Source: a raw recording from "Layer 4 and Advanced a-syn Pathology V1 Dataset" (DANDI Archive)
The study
Alpha-synuclein preformed fibrils, which seed Lewy-like aggregates, were injected into mouse primary visual cortex (V1). Neuronal calcium was then imaged in vivo, in layer 4 (Scnn1a-Cre:GCaMP8s mice, 3-6 months after injection) and at advanced pathology (Thy1-jRGECO1a mice, 11-13 months).

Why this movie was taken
It is one of many runs, visual stimulation or spontaneous, collected to follow V1 activity. Live Scnn1a-Cre:GCaMP8s mouse 1238, 3 months after injection; whether of fibrils or control is not stated. The run is labelled DG, read as drifting gratings; stimulus times are not stored. Two-photon GCaMP8s, mainly in layer 4 excitatory neurons, brightens when they fire; it does not label aggregates. Left: fluorescence, fixed contrast. Right: same field, dF/F above each pixel's 30th percentile in this clip, 0% (black) to +54% (white); decreases are not shown, fine speckle is noise and embossed edges are motion. Imaged at 10 Hz, 4 frames averaged (0.4 s per movie frame); 150 frames, 0-59.6 s, an excerpt (raw frames 132-731 of 1500). Rigidly aligned and smoothed; bleaching uncorrected. Scale not recorded; view may be rotated or mirrored.

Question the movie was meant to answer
Do labelled V1 neurons change their calcium signal during the visual stimulation run, and if so, which, when and how strongly?

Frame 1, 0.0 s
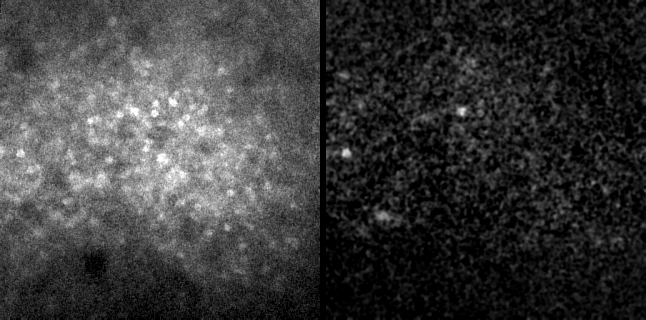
The tissue is primary visual cortex in a live mouse, where layer 4 excitatory neurons receive visual drive from the thalamus, amplify it through local recurrent connections and pass it mainly to layer 2/3, while inhibitory neurons, unlabelled here, keep firing sparse. When a labelled neuron spikes, calcium enters through voltage-gated channels and GCaMP8s brightens, rising faster than one movie frame and fading more slowly. In mouse V1, many such cells prefer particular grating orientations or directions, so drifting gratings should recruit changing subsets. The wider study asks whether seeded alpha-synuclein alters this activity; this animal's treatment is unknown and aggregates are invisible here.

At this moment most of the population is near its own baseline, while a few cells are active. The fluorescence view shows dozens of compact somata within hazy neuropil, but static brightness also depends on expression and focus. The dF/F view isolates two soma-sized signals, one among the brightest central cells and one near an edge of the field, plus a weaker, broader patch that may be neuropil or out-of-focus cells. The cell-free dark spot is probably a blood vessel. The clip opens about 13 s into the run, so these cells could be stimulus-driven or spontaneously active.

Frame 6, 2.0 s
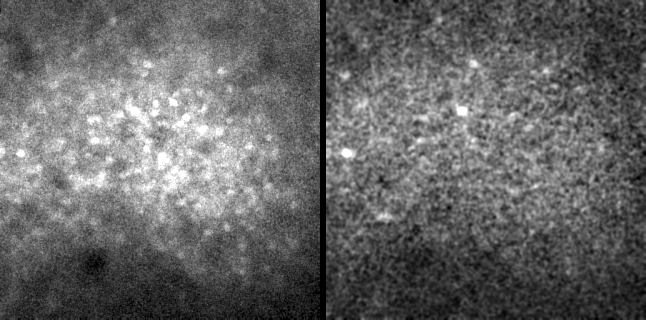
The labelled network moves from sparse firing into a broad rise in activity. Until 0.8 s the two cells noted earlier stand out against a quiet background. From 1.2 s GCaMP8s climbs across the whole field, steepest between 1.6 and 2.0 s, when the average reaches about 25% above baseline. The diffuse part probably sums calcium in many dendrites and axons with out-of-focus somata, as shared thalamic and recurrent input recruits the population; in layer 2/3 of mouse V1, neuropil signals are likewise coherent over hundreds of micrometres (PMC5519560).

Individual cells differ on top of this. The edge neuron weakens at 0.8 s, then strengthens from 1.2 s, suggesting renewed spiking. The central neuron stays active; its extra brightness at 2.0 s comes largely from the diffuse rise around it. Another soma beyond it becomes distinct, and several others brighten.

The rise is proportionally just as large, about 20%, over cell-poor tissue and over the vessel, so the diffuse signal is not confined to the neurons in focus. In raw brightness it is about 2.5 times larger in cell-rich tissue than over the vessel, so light added evenly from a stimulus screen could explain only part. Grating onset, arousal, locomotion or a focus shift could all produce it.

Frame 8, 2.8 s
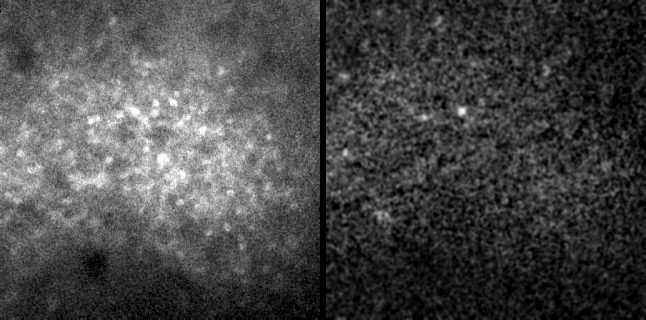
The broad population event ends almost as fast as it began: shared drive has probably dropped, and calcium is being pumped out of many cells and processes at once. Diffuse GCaMP8s signal falls most between 2.0 and 2.4 s, then more slowly towards baseline at 2.8 s. Such a fast fall is plausible for this sensor once synchronous spiking stops. A rise and fall lasting about 1-1.5 s fits a brief synchronous burst, or an onset response that adapts, better than sustained drive, but a transient focus shift could also produce it.

The neurons do not decline together. The soma beyond the central cell fades first. The edge neuron is still strong at 2.4 s and clearly weaker by 2.8 s, while the central neuron keeps the same excess over its surroundings, suggesting that it continues spiking as the shared signal drains away around it. The weak, broad patch also persists. A small soma beside the central neuron stands out at 2.8 s; it was already slightly above its surroundings earlier, so this is a modest increase in a weakly active cell and not a clear new response.

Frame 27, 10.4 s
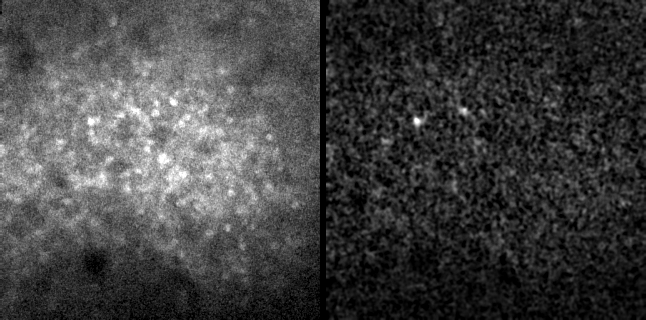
A few persistent and turn-taking neurons carry the clear activity while the shared signal keeps swinging. The central neuron stays above its surroundings almost throughout, dipping mainly at 8.4 s, when the tissue moves. GCaMP8s would have decayed within a second or two of a single burst, so this cell is probably firing repeatedly.

Other cells come and go. The edge neuron and the broad patch fade by about 4.0 s. The soma beyond the central cell, seen during the first broad rise, is active again from 4.4 to 7 s and strongest at 5.6 s, and a further soma on the other side of the centre joins at 6.8-7.6 s. From 8.8 s a previously quiet neuron climbs, reaches the top of the dF/F display by 9.2 s and stays strong at 10.4 s, with a weaker companion nearby. It lies directly beside the small soma seen at 2.8 s, so these look like separate neighbours. Such salt-and-pepper recruitment is typical of mouse V1 and would fit a change of grating, though spontaneous firing could also produce it.

Diffuse signal rises briefly at 4.4, 6.4-6.8, 8.4 and 9.2 s, by 16-18% at its peaks, and falls between them. Cell-poor tissue and the vessel follow in proportion, so shared input, arousal and focus changes remain possible.

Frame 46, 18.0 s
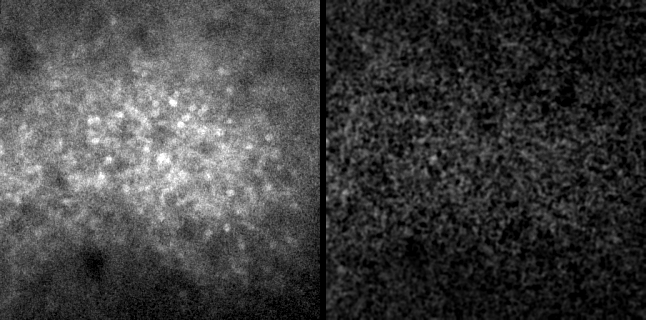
The network loses its last strongly active neurons, and what follows is weak shared activity rather than clear single-cell responses. The two neurons still active at 10.4 s remain distinct at 11.6 s, one strong and the other weaker. By 12.8 s only a trace is left at the stronger one, a fall that GCaMP8s could show once spiking stops. Even the persistently active neuron's run therefore ends here, and its activity looks like a long bout rather than continuous firing. The tissue pattern at 14 s is as sharp as before, so a focus change does not explain its loss. The weaker of the pair flickers back faintly at 16.4-16.8 s.

Diffuse signal bottoms out at 12.4 s, then swings up briefly at 14.8, 16.4 and 18.0 s and falls back each time within about a second. At 18.0 s one or two somata are only slightly above the background. The largest swing, at 14.8 s, is proportionally as large over cell-poor tissue and the vessel as in cell-rich tissue, and none recruits an obvious neuron subset, so fluctuating arousal, weak shared input or small focus shifts explain them at least as well as grating-tuned responses. The quiet spell could be an interval between stimuli, or gratings these cells do not prefer.

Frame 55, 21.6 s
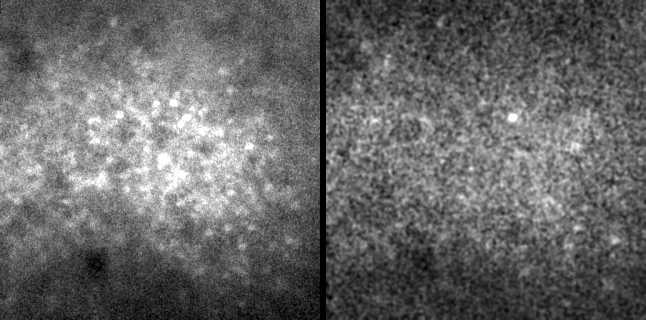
The labelled population goes from one of its quietest states into the strongest broad activation so far, this time with one clearly recruited neuron. The weak shared signal fades after 18.8 s, and by 20.4 s most tissue is at or below its clip baseline, suggesting reduced shared drive. One soma flickers faintly at 20.0 and 20.8 s. Diffuse GCaMP8s partly recovers by 20.8 s, then climbs steeply to 21.6 s, by about a third in cell-rich tissue.

The strongest neuron shows no clear signal at 20.8 s, emerges at 21.2 s and far exceeds its surroundings at 21.6 s, also brightening in fluorescence. It is the central soma that was active at 6.8-7.6 s, so it is being recruited again, probably by a burst of spikes. The diffuse rise probably sums weaker activity in many processes and out-of-focus cells. Several other somata stand out modestly, mostly on the side of the field away from the earlier edge neuron.

The rise is only slightly smaller over cell-poor tissue and the vessel, about 27%. It comes about 20 s after the first large event, but smaller rises lay between them, so there is no sign yet of a fixed rhythm. Grating onset or arousal could raise the whole population, and a focus shift could contribute to the diffuse part.

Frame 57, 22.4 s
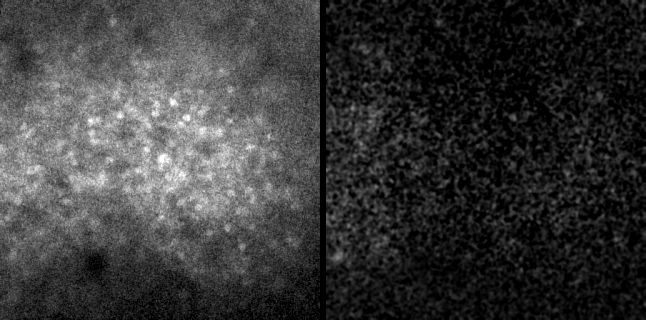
This broad event collapses within 0.8 s, so the shared drive was again brief rather than maintained. Diffuse GCaMP8s signal falls by 22.0 s, and by 22.4 s the central tissue is close to its clip baseline. That is lower than the level the first event had reached 0.8 s after its peak. Reduced network drive, perhaps with recurrent inhibition, could explain this, but the drop also reaches the dim, cell-poor tissue and the vessel, so a small focus shift may contribute.

The strongly recruited neuron decays in step: still distinct at 22.0 s, it leaves only a trace at 22.4 s. This fits one short burst followed by calcium clearance, unlike the persistent central neuron, which outlasted the first event. The modestly active somata are already indistinct at 22.0 s. Weak signal lingers on the side of the earlier edge neuron, where one soma stands out faintly at 22.4 s, so the decline is not uniform. A transient grating-onset response or passing arousal remains possible.

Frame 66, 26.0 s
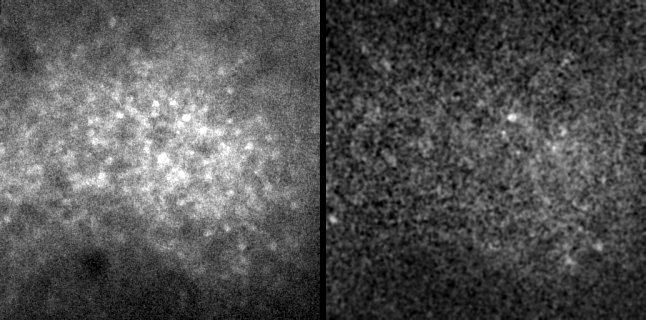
The labelled population sinks back to its floor, then enters another broad activation with a small set of cells riding on it. Diffuse GCaMP8s signal falls further after 22.4 s, with small rebounds at 23.6 and 24.4 s, and at 24.0 and 25.2 s almost all tissue is at or below its clip baseline, much as at 20.4 s. Weak shared drive probably contributes, but such a uniform dip, including cell-poor tissue, could also be a focus shift.

Diffuse signal returns by 25.6 s, more strongly on the side away from the earlier edge neuron, before distinct somata appear. At 26.0 s one neuron jumps well above its surroundings and brightens in fluorescence, suggesting a spike burst within about 0.4 s. It is the same soma that fired at 21.6 s, so this cell tends to join broad rises. Several weaker somata join it, mostly on the same side, while another neuron at the edge of the field, on the earlier edge neuron's side but a different cell, flickered at 22.8 and 24.8 s and is clearly active at 26.0 s.

This rise comes only 4.4 s after the last, weakening a regular 20 s rhythm; closer-spaced gratings or arousal remain possible. Cell-poor tissue and the vessel also rise, by 15-18% against 23% in cell-rich tissue, so part of the diffuse change may not come from neurons in focus.

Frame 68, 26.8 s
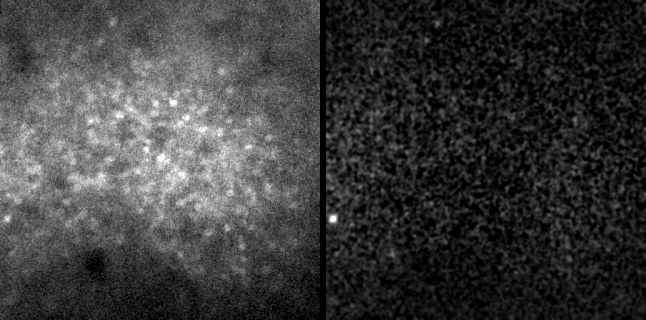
This broad event ends as quickly as the one before, but one neuron runs against the trend, increasing its activity while the rest fall quiet. Diffuse GCaMP8s signal drops most between 26.0 and 26.4 s and is only slightly above baseline by 26.8 s. The recurring central neuron is only faint at 26.4 s and then lost, consistent with one short burst followed by calcium clearance, and its weaker companions are largely gone by 26.4 s.

The second edge neuron, faintly active at 24.8 s, instead strengthens at each step. By 26.8 s it reaches the top of the dF/F display, with a rise of about 60%, and it brightens in fluorescence too. It is probably firing repeatedly, with calcium building faster than it clears. A global focus shift would not readily explain this isolated climb. Selective grating drive is possible, as is spontaneous bursting.

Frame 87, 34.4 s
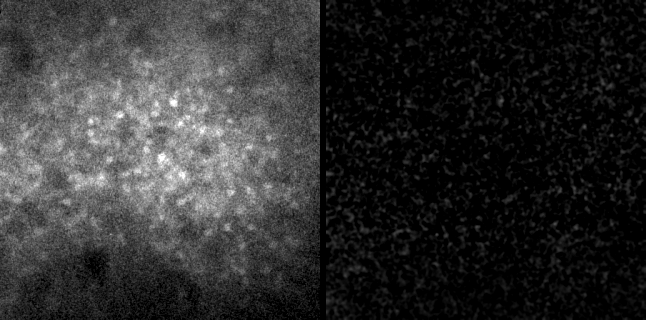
The edge neuron that peaked at 26.8 s winds down, and the population settles into weak, unsteady shared activity with only brief single-cell responses. That neuron is barely visible at 28.0 s, clear but smaller at 29.2-29.6 s, faint at 30.4 s and lost by 32.0 s. Its first fall fits calcium clearance after intense firing. Diffuse signal also rises during the rebound, but the neuron's excess over its immediate surroundings grows too, so renewed spiking is more likely than shared input or focus alone.

Diffuse GCaMP8s signal is near or below baseline at 28.0 and 33.2 s and higher at 28.8-30.0 and 32.0 s; cell-poor tissue and the vessel follow, so these swings need not be neuronal. A few somata stand out modestly at 29.2 s, among them the one beyond the centre that was active at 5.6 s. At 32.0-32.4 s the neuron that dominated at 9-11 s returns, and it is clearest at 32.4 s, after the diffuse signal has gone, so it was probably firing on its own account. None is distinct at 34.4 s, when drive appears low; an inter-stimulus gap is possible.

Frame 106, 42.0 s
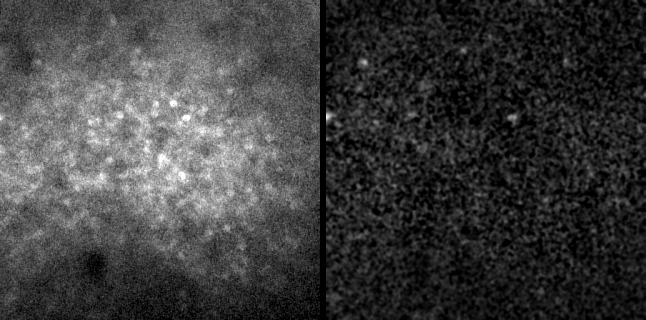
The labelled population stays weakly driven overall, but a small group of neurons on one side fires strongly and recurs. The neuron that had returned at 32.4 s flickers alone at 36.0 s. A neuron cut by the field border then appears at 36.8 s, while most tissue is near baseline, reaches the top of the dF/F display at 37.2-38.0 s, weakens by 38.8 s, is almost lost at 39.2-40.0 s and is strong again from 40.8 to 42.0 s. A second soma on that side follows the same course, peaking near 60% at 37.6 s, and a third is clearest at 40.8 s. By 42.0 s the central soma that fired at 21.6 and 26.0 s is active again, this time without a large broad rise.

Repeated bursts from the same cells could reflect a preferred grating or shared local input. The dropout near 39.6 s coincides with a uniform dip that includes cell-poor tissue, so focus shift may exaggerate it, and sideways motion could affect the border cell. Diffuse GCaMP8s signal also rises at 35.6, 37.6 and 40.8-42.0 s, but by less than 10%, and these swings remain ambiguous. The two cells firing together at 37.6 s, far above that, are the clearest evidence of selective firing here.

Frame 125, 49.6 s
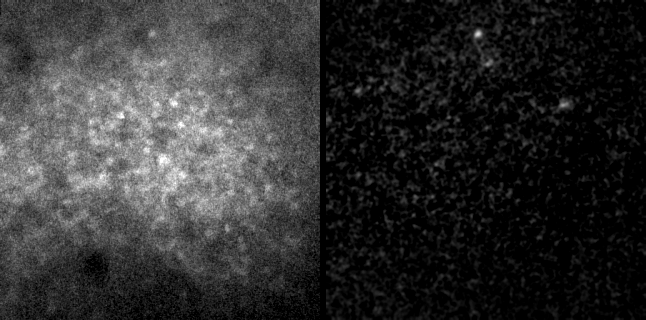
A short broad rise passes at 42.8 s, and activity then moves from the one-sided group to a different small set of neurons. The rise is about 20% from its preceding low and as large over the vessel as in cell-rich tissue; the tissue pattern also blurs through 43.2 s, so movement contributes. By 43.2 s the border cell and its companions are largely lost and the recurring central cell is fading, as expected when bursts end, though blur may speed the loss.

A neuron in the sparser tissue beyond the cell-rich zone is strongly active from 43.6 s, with a weaker soma nearer the centre that lasts only to about 44.4 s. The first declines by 45.6 s but stays above its immediate surroundings through 49.6 s; it nearly vanishes in dF/F at 47.2 s because all the tissue dips then. It is therefore probably firing at a reduced rate, not stopping and restarting. Another soma stands out at 47.2 s during that dip and remains visible through 49.6 s, so general brightening cannot explain its onset. The strongest late response comes from a neighbour of the persistent cell, faint at 48.4 s and bright in both views at 49.6 s, probably from a spike burst.

This turnover would fit a changed grating, but spontaneous firing remains possible.

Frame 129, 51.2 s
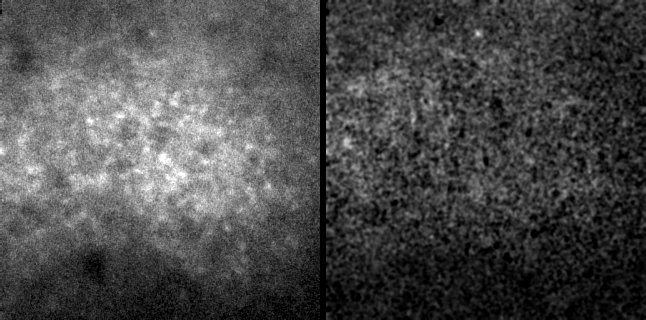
The labelled population shifts from sparse single-cell firing into another broad activation while most previously active neurons wind down. The soma active since 47.2 s is faint at 50.0 s and lost by 50.4 s, and the neuron firing since 43.6 s sinks into the rising background by 50.8 s. Its stronger neighbour stays clear through 50.8 s and is still distinct at 51.2 s, probably a longer burst.

Diffuse GCaMP8s signal wavers at 50.0-50.4 s, then climbs through 50.8 s to 51.2 s. One flank leads: an elongated patch, perhaps neuropil and out-of-focus somata, brightens at 50.8 s, and a soma nearby grows from faint at 50.4 s to distinct at 51.2 s. The rise is about 16% in cell-rich tissue and 9-10% over cell-poor tissue and the vessel, which favours shared neuronal drive from a grating or arousal. However, the somata blur in fluorescence and small local dark spots appear in dF/F, so tissue movement or a focus shift contributes. The event is about half the size of the 21.6 s rise and no larger than several others.

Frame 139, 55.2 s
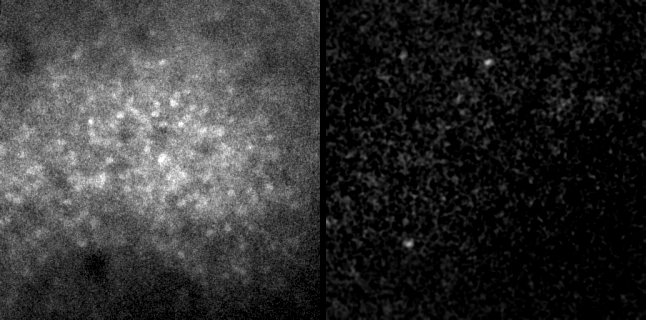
The broad event gives way to the clearest multi-cell response of the clip: at least eight neurons across the field are active by 52.4 s. At 51.6 s the tissue visibly shifts and many somata blur, yet one neuron is already at the top of the dF/F display. By 52.0-52.4 s the others are distinct, while the diffuse GCaMP8s signal swings up and down without following them. They were probably recruited by a common input, since most are scattered.

Several have fired before. The saturated neuron is the one that dominated at 9-11 s; it weakens after 53.2 s, fitting a short, intense burst. The long-active central neuron of the opening seconds returns at 52.4 s. The sparse-tissue neuron and its companion from 44 s fire together again. A neuron not active before, in sparser tissue on the other side of the cell-rich zone, has the largest rise, about 85% at 52.8 s. It and the sparse-tissue neuron stay strong through 54.8 s and fade by 55.2-55.6 s, suggesting firing sustained for about three seconds. A weaker soma joins only at 54.0 s.

A preferred grating would explain this set, but spontaneous co-firing remains possible. The 51.6 s movement could have triggered or accompanied it. Focus alone does not explain it: by 53.2-54.0 s the tissue matches its appearance in the opening seconds, when the two strongest cells were dark.

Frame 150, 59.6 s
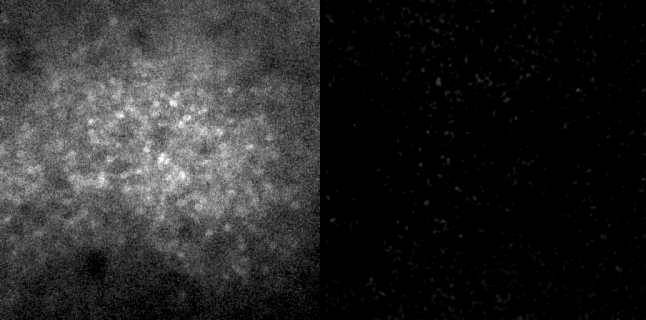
The multi-cell response ends completely, and the labelled population finishes the clip nearly silent after weak shared swings. The two long-lasting neurons, still visible at 55.2 s, leave only faint traces at 56.0 s, as expected when firing stops and calcium is cleared. At 56.4 s the whole field, vessel included, drops to its lowest level of the clip. Diffuse GCaMP8s signal then rises on one flank at 56.8 s, falls, returns over the cell-rich tissue at 57.6 s, and fades through 58.8 s. Weak shared drive is possible, but the one-sided start also suits a focus shift or tilt. The second edge neuron, which peaked at 26.8 s, brightens modestly at 59.2 s and is lost in the final dip. By 59.6 s almost all tissue is at or below baseline; low drive or focus could contribute, but bleaching is unlikely, because the baseline has been steady since about 10 s.

Across the clip, individual neurons clearly change their calcium signal, several exceeding 54%, in small changing subsets whose members often return, alongside many brief, broad rises, of which those at 2.0 and 21.6 s are the largest. Without stimulus times, grating responses cannot be separated from spontaneous or arousal-linked firing, nor can any synuclein effect be inferred.

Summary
Layer 4 excitatory neurons in V1 receive thalamic input and amplify it through recurrent connections, while inhibition keeps firing sparse. GCaMP8s reports the calcium that spikes bring in. Over the clip, small sets of neurons took turns, and many of the same cells returned. A central neuron was active from 0.0 s to about 12 s, probably firing repeatedly. A neighbour joined at 9-12 s, an edge neuron climbed from 24.8 to 26.8 s, a one-sided group fired at 36.8-42.0 s, and a neuron in sparser tissue was active from 43.6 s. At 52.0-52.8 s at least eight neurons fired together, two staying strong to 54.8 s. The population ended nearly silent.

The whole field also brightened briefly more than a dozen times, most strongly at 2.0 and 21.6 s (about 25%), with smaller rises at 4.4, 6.4, 9.2, 26.0, 42.8 and 51.2 s among others. Each of the two large rises collapsed within about a second. The dark vessel followed them, often by a similar fraction, and light over a vessel is mostly out-of-focus background (PMC7028383), so this signal does not report only the neurons in focus. Shared input or arousal could explain it, with focus shifts adding to some rises, clearly near 42.8-43.2 and 51.2-51.6 s.

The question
The movie answers it partly. Labelled neurons clearly change their calcium signal. Several reach the display limit of +54% over a quiet background, at 10, 26.8, 37.2-38.0 and 52-54 s, and the largest rise measured is about 85% at 52.8 s. Most other visible somata show no strong response of their own.

The movie does not show that gratings caused these changes. Without stimulus times or arousal measures, neither tuning nor reliability can be judged, and the broad rises show no reliable rhythm. A spontaneous run from the same mouse a month later also has brief broad rises, up to about 16%, so they do not require a stimulus. The quiet end could be a gap, an ineffective grating or a focus dip; bleaching is unlikely, since the baseline is steady after about 10 s. Nothing can be inferred about synuclein.

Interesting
First, some responses were long. The central neuron stayed active for about 12 s, and the sparse-tissue neuron stayed above its surroundings for most of 43.6-56 s, while others lasted 0.4-3 s. Tissue sharpness at 14 s matched the opening seconds, so focus does not explain the central neuron's silence. I am fairly sure of the durations, not the cause. The full run and targeted electrophysiology would test whether these are firing bouts.

Second, neurons differed in their link to the shared signal. One central soma was recruited at both 21.6 and 26.0 s, on broad rises, while the edge neuron strengthened as the population signal collapsed (26.0-26.8 s). They may differ in how strongly they share common input. The central soma also fired at 42.0 s without a large rise, so its coupling is not absolute. Confidence is moderate; neuropil-corrected traces over the whole run would test it.

Third, the group at 52.0-52.8 s included cells that had been active together before: three at 9-11 s and two at 44 s. They may be recurring ensembles, as described in layer 2/3 of mouse visual cortex (PMC8376248). Confidence is high that the same cells returned and low that they form an ensemble, since the tissue also moved at 51.6 s. Testing needs recurrence across trials against shuffled data, with pupil, running and axial-motion records.

